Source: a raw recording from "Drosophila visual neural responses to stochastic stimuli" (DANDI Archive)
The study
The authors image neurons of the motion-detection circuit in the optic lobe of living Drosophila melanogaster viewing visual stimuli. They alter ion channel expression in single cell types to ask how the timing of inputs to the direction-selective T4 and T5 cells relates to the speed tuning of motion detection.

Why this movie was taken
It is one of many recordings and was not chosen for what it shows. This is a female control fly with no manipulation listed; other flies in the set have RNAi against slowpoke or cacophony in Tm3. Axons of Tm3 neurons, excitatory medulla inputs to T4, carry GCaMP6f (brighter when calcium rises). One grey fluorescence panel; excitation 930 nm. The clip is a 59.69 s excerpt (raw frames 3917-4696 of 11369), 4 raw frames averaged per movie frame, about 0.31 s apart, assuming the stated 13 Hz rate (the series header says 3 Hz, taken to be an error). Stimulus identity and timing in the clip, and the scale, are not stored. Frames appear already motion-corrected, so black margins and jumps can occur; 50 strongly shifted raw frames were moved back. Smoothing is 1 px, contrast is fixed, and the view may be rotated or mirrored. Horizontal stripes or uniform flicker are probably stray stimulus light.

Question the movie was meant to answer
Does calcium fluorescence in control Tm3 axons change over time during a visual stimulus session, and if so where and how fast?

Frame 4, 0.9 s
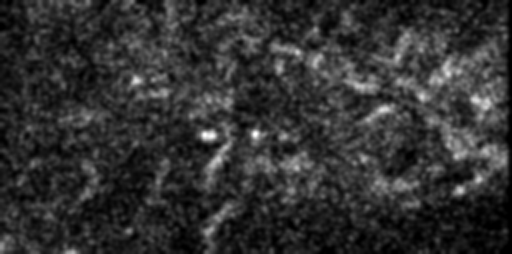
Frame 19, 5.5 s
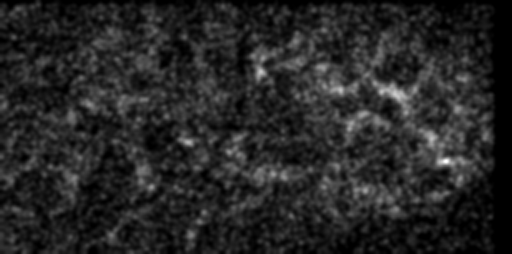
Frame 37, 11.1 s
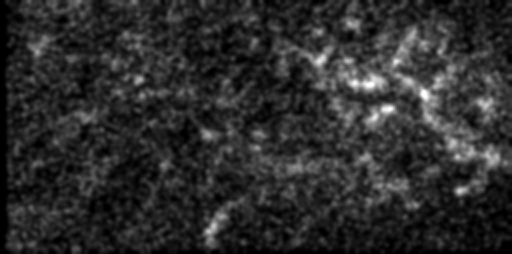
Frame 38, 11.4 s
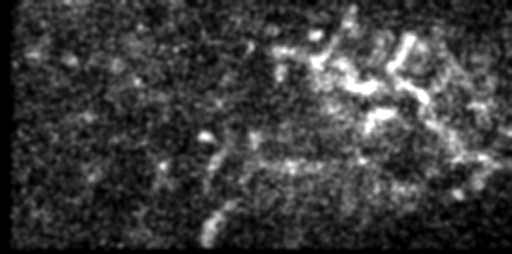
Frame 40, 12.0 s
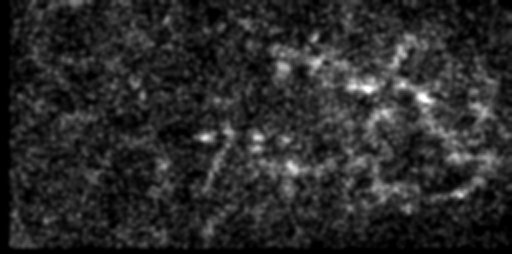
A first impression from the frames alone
Tm3 axons alternate between about 5 s active and 5 s quiet phases, with six onsets roughly 10 s apart. Seen: activity begins near 0.9, 11.1, 21.5, 31.4, 41.2 and 51.7 s, with low signal in between (18.5, 28.9, 39.1, 49.2 s). The same axons are traceable faintly in quiet phases and brightly in active ones, and several onsets lack sideways movement. Established: Tm3 responds to brightness increments. Inference: stimulus and blank epochs probably alternate. The rhythm could also test the assumed 13 Hz rate, because a true 3 Hz rate would stretch the cycle more than fourfold.

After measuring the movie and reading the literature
Fly visual axons follow a five-second stimulus cycle
In one fly, visual nerve fibres brightened for about 5 s and then went quiet for about 5 s, six times in a minute, most likely because the display alternated between flicker and plain grey; four of five other flies followed the same cycle at least weakly, and one barely did.

The key test, alignment with the stimulus log, cannot be run because no log is stored; the cause below is inferred.

Tm3 neurons carry brightness increments to T4 motion detectors (established). In this control fly their axons alternate between about 5 s of fluctuating calcium and about 5 s near baseline, in 6 of 6 cycles, with onsets where the reader put them and a spectral peak at 0.100 Hz. The change is axon-shaped, remains without black margins (72.8 against 37.9) and survives removal of row-wise light. It is not arbor-wide: a minority of tiles rise, and one lower-right spot dims. Averaging four raw frames cannot create a 10 s cycle, but one minute and one plane limit the claim.

The reader inferred alternating stimulus and blank. Stray projector light supports this: regular 18 px stripes in quiet phases, irregular bands in active ones, alternating every 10 s above a shuffled null in 6 of 6 movies, weakest in the main one (r=0.29, p=0.006). Two slowpoke-RNAi flies cut from identical raw frames share fine axon fluctuations: r=0.47 after light correction, the best of 720 epoch orderings (0.60 uncorrected). Two control flies switch on at session frames 3925 and 3929, a match with about 7% chance alone. Row-by-row light matching between flies failed. Uniform grey against flicker is inference.

The cycle is about 130 raw frames: 10 s at 13 Hz, 43 s at 3 Hz. The nearest paper opened, PMC10522332, reports 6-13 Hz imaging and grey interleaves typically of 5 s, favouring 13 Hz. The source paper could not be opened. Nothing in the submitted rhythm looks new: it is the protocol seen through responsive neurons.

The axon rhythm is clear in 3 of 5 other movies, all RNAi flies, irregular in control 147 and mostly absent in control 210. In 210 the light shows six stimulus epochs, but tiles rising number 0, 3, 1 and 0 of 377, then 45 and 142. Leak strength across rows is similar throughout, though frame-to-frame light variation was lower in epochs 1-3, epoch 4 has a tiny rise (z=2.7), and the image shifts around both responses. Changed responsiveness, weaker stimulus, movement and blocked vision all remain open, in one fly. Trial-wise failures with a shared gain are reported for optic glomeruli (PMC9651947); the paper on behavioural state in the ON pathway could not be opened. Scoring every epoch of recording 15982210 against its stimulus log and movement would decide.

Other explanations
1. Spontaneous Tm3 or network rhythm near 0.1 Hz: about 3%. Against: shared fine structure in the slowpoke pair (1 of 720 orderings) and the light clock in 6 of 6 movies. For: the main movie's own light clock is weak; 147 has one off-grid flare.
2. Stray light mistaken for calcium: about 1% as main cause. For: dark pixels rise by 3.8 and shared light inflated the pair correlation. Against: axon-shaped change surviving row subtraction, and flat axons in 210 under full light flicker.
3. Motion or focus: below 1%. Against: margin-free frames, negative shift correlation. Axial movement was not measured.
4. Wrong frame rate (3 Hz): about 3%; the alternation would stay but last 43 s.
5. Side observation in 210 (4 of 6 epochs without detectable response): changed responsiveness or visual access about 55%; stimulus content differing in a way the leak does not show about 20%; focal plane or brain movement about 25%.

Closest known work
Nearest opened: PMC10522332, apparently the same lab (it cites the lab's projector set-up; 930 nm; 6-13 Hz). Same: uniform interleaves that 'typically lasted 5 s'. Differs: T4, T5, HS and CH cells with gratings, not Tm3 with noise. What is left as new in the submitted rhythm: nothing beyond showing the protocol in Tm3 axons.
PMC6823504 (opened): Mi1 voltage and glutamate at about 13 Hz with full-field stochastic flicker; the stimulus is described as a 10 min presentation.
PMC9651947 (opened): optic glomeruli sometimes fail to respond to a normally effective stimulus, with a shared gain; nearest to the 210 side observation. What would be left as new there is the cell type (medulla Tm3) and four successive failures, in one fly.
PMC3012687 (opened): optic lobe electrical activity gated by behavioural choice; no cell type.
Strother et al. 2018, 'Behavioral state modulates the ON visual motion pathway of Drosophila' (cited in PMC13211874): not openable, a lead only that may already cover the side observation.
Source paper PMC9474608: not openable.

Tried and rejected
Row-by-row matching of stray light between flies (531 against 681; main against 210): no reliable match, although the overall row-median signal did agree for the slowpoke pair (r=0.77).
Slowpoke-pair r=0.60 without light correction: replaced by 0.47 after correction.
Same within-epoch waveform in each fly: raw between-epoch r 0.19 (main), 0.33 and 0.38 (slowpoke), 0.80 (cacophony); residual values are forced negative and uninformative.
Wide-band stripe power: misleading in the main movie, replaced by the 18 px fit.
147's flare of a few columns, slower decay in the cacophony fly (one animal) and the lower-right decrease: not pursued.

